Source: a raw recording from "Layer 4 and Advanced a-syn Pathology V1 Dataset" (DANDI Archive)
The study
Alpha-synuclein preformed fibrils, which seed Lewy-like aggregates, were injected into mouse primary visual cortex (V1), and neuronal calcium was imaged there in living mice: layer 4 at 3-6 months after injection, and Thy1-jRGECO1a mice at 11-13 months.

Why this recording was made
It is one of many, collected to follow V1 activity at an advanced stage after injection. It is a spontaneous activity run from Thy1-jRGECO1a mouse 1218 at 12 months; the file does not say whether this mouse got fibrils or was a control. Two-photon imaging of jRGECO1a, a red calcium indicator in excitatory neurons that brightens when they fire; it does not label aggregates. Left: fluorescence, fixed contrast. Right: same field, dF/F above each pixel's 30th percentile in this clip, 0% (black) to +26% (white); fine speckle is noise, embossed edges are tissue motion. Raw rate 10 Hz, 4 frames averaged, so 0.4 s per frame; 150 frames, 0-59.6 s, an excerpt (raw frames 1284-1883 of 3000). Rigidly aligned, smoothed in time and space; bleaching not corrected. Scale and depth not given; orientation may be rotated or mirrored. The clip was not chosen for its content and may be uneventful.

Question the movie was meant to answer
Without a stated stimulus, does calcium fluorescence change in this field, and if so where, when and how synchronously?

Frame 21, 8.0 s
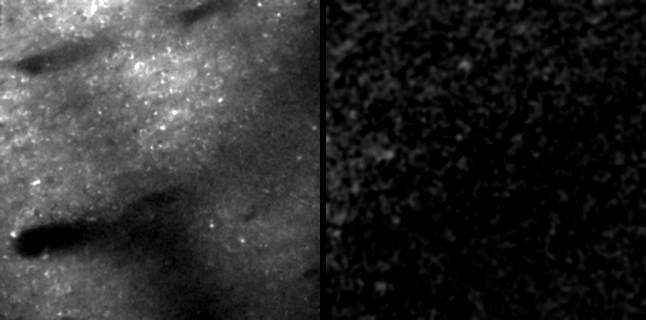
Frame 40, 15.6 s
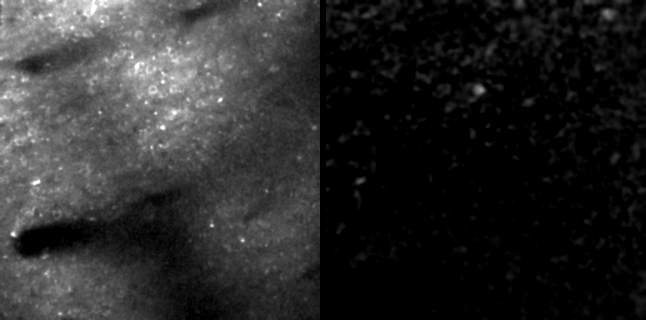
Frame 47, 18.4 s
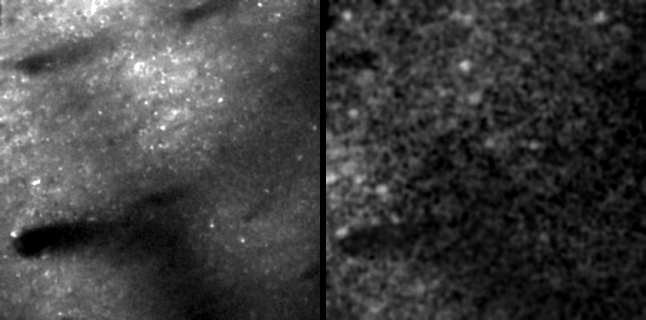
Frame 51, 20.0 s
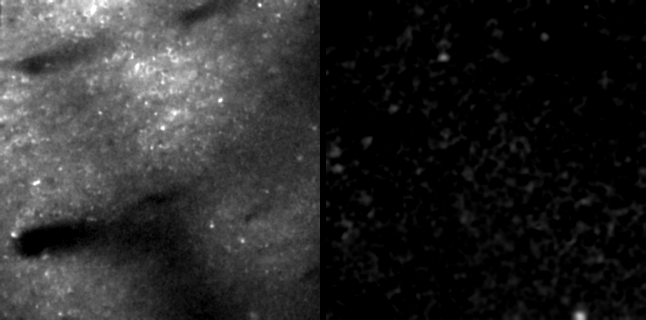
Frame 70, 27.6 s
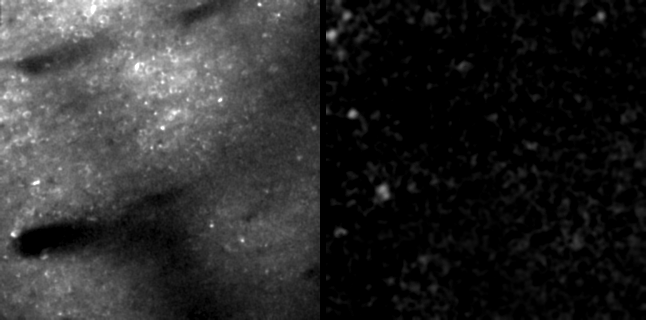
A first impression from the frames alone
One cell often becomes active in the lull just before a shared upswing, a candidate early or 'leader' neuron. Frames: by position, the same compact source is lit at 8.4, 18.4, 22.0, 27.2-28.8, 32.0 and 53.2 s and from 55.6-57.6 s, and weakly at 35.6 and 38.8 s. The notes treat it as re-recruited. Its timing is the new point: it is visible with near-quiet surroundings at 8.4, 27.2-27.6, 32.0, 53.2 and 56.0 s, each time shortly before neuropil rises (about 9.2, 28.0, 32.8, 53.6 and 57 s). It does not lead every event and was not prominent in the first one at 2.0 s. Inference: a very excitable neuron may reach threshold first as excitability recovers, or may help start the event. Upswings are so frequent that any active cell will often precede one, so chance is a serious alternative.

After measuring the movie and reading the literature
Frequently active cell, no consistent lead found
In one minute of recording, one mouse brain cell flashed about a dozen times, sometimes alone just before its neighbourhood brightened, but only 2 of 20 shared brightenings followed its flashes within about a second, no more than chance.

No consistent lead was found: 2 of 20 shared upswings follow this cell's onsets by 0.2-1.2 s, and 3 of its 12 onsets precede an upswing by that interval, against 31% by chance (p=0.78). Two needed tests could not be run: averaging over all 3000 raw 10 Hz frames, and stimulating the cell.

The cell is real. It sits at row 113, column 27, keeps its place to about 2 pixels over twelve flashes and looks like a soma. Movement is at most a quarter pixel. Several flashes do stand alone in lulls, as the first reader wrote.

Their timing is scattered. The cell is ahead by 0.36 s at 8.1 s and 0.57 s at 27.4 s, within one frame at 53.2 s, 1.7-2 s ahead at 31.3 and 55.4 s, and late at 2.8, 18.3, 35.2 and 41.3 s. Against the global signal none of 256 settings reached p<0.05 (minimum 0.072). The pattern that caught the eye, a lull onset then an upswing within 2 s, occurs 6-7 times against 3.9-5.4 expected, p 0.16-0.39.

Some results lean the other way. Against the local signal 2 of 256 settings fell below 0.05 (minimum 0.022, uncorrected, both 0-2 s windows), about what searching would give. Planted leaders were found with power 0.97-1.00 when every event led, but 0.43-0.63 when half did, so an occasional or slow lead stays open.

Why it looked like a leader: an upswing begins within 2 s of a random moment 77% of the time, and this cell has the most events of 28 at every fixed threshold (11 against a median of 3 at 12%). Scaled to each cell's variability it only ties for 4th, and its trace is the noisiest. Its coupling is 5th lowest of 28 before neuropil subtraction but ordinary after it. That its timing is independent of the upswings is inferred.

In four other movies (three mice in all with this one) 0 of 78 cells led at the fixed threshold and 0 of 96 at the scaled one. This cell was not found in its mouse's other runs.

The clip is a 60 s excerpt, four frames averaged and smoothed over neighbours, from an indicator that halves in 110-180 ms. Leads under about 0.4 s are invisible, and averaging can shift apparent order by a frame. The flashes themselves span several frames and are not made by it.

Nearest opened work: consistent burst leaders in culture, which this cell does not match. The record is silent and no paper was found. The mouse's treatment is unknown, so nothing here bears on alpha-synuclein.

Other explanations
1. Weak, slow or occasional lead (half or fewer of its events, or 1-2 s ahead): about 10%. For: leads at 8.1, 27.4, 31.3 and 55.4 s; 0-2 s windows give the lowest p values (0.072 global, 0.022 local). Against: these are the best of 512 settings, uncorrected; the reader's own pattern gives p=0.16-0.39. Power for a half-time leader is only 0.43-0.63, so not excluded.

2. Consistent short-latency leader or initiator: about 2%. Against: 2 of 20 upswings, trails at least four; planted leaders are found with power 0.97-1.00 when all events lead and 0.71-0.93 when 70% lead. Causation is untestable here.

3. Processing shapes the apparent timing: about 5%. The 1-2-1 filter spreads onsets by up to a frame; full annulus subtraction hides activity that is synchronous with neuropil and makes quiet-period activity stand out. Neuropil coefficients 0, 0.5, 0.7 and 1 all fail to give a significant lead against the global signal.

4. Flashes made by motion, repeated frames or saturation: about 1%. Shift <=0.25 px, no duplicate frames, 0.1% of left pixels at the upper limit.

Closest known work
PMC3704672 (opened), nearest to the claim: leader neurons in rat cortical cultures that consistently fire first in network bursts. Same idea; in vitro, electrical, and with a consistent lead that this cell was not found to have.
PMC13171287 (opened at passages): macaque V1/V4 neurons range from tightly coupled choristers to loosely coupled soloists. Context only: after neuropil subtraction this cell's coupling is ordinary, so I do not call it a soloist.
PMC8643497 (opened at passages): striatal fibril seeding, two-photon imaging in somatosensory cortex; more spontaneous activity, higher correlation during whisking. Different area and readout; this mouse's treatment is unknown.
PMC6181368 (opened at passages): Thy1-jRGECO1a half-decay 110-180 ms, faster than the clip's 0.4 s frames.
PMC9950142 (abstract only): neuropil two-photon signal follows LFP.
PMC10275485 (abstract only): pattern-completion neurons in a V1 model.
Nothing is left as new: no lead was established.

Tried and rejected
Average cell signal around upswing onsets: near zero at -0.8 and -0.4 s (0.2%, -0.3%), peak at +0.4 to +0.8 s; biased against leaders by subtraction, so not the main test. Three of 28 other cells had low uncorrected p on that average (about 0, 0.01, 0.02), but no cell led in the event tests. The 3-MAD threshold leaves only 5 target events, so fixed thresholds were added. My first statements that the cell is simply the busiest and is weakly coupled were narrowed after a check: busiest holds at fixed thresholds only, weak coupling only before neuropil subtraction. A missed upswing at the clip end was added and the sweep repeated. Template search for the same field in this mouse's other runs scored 0.43-0.46, no better than in other mice (0.42-0.48); self-control 0.99.

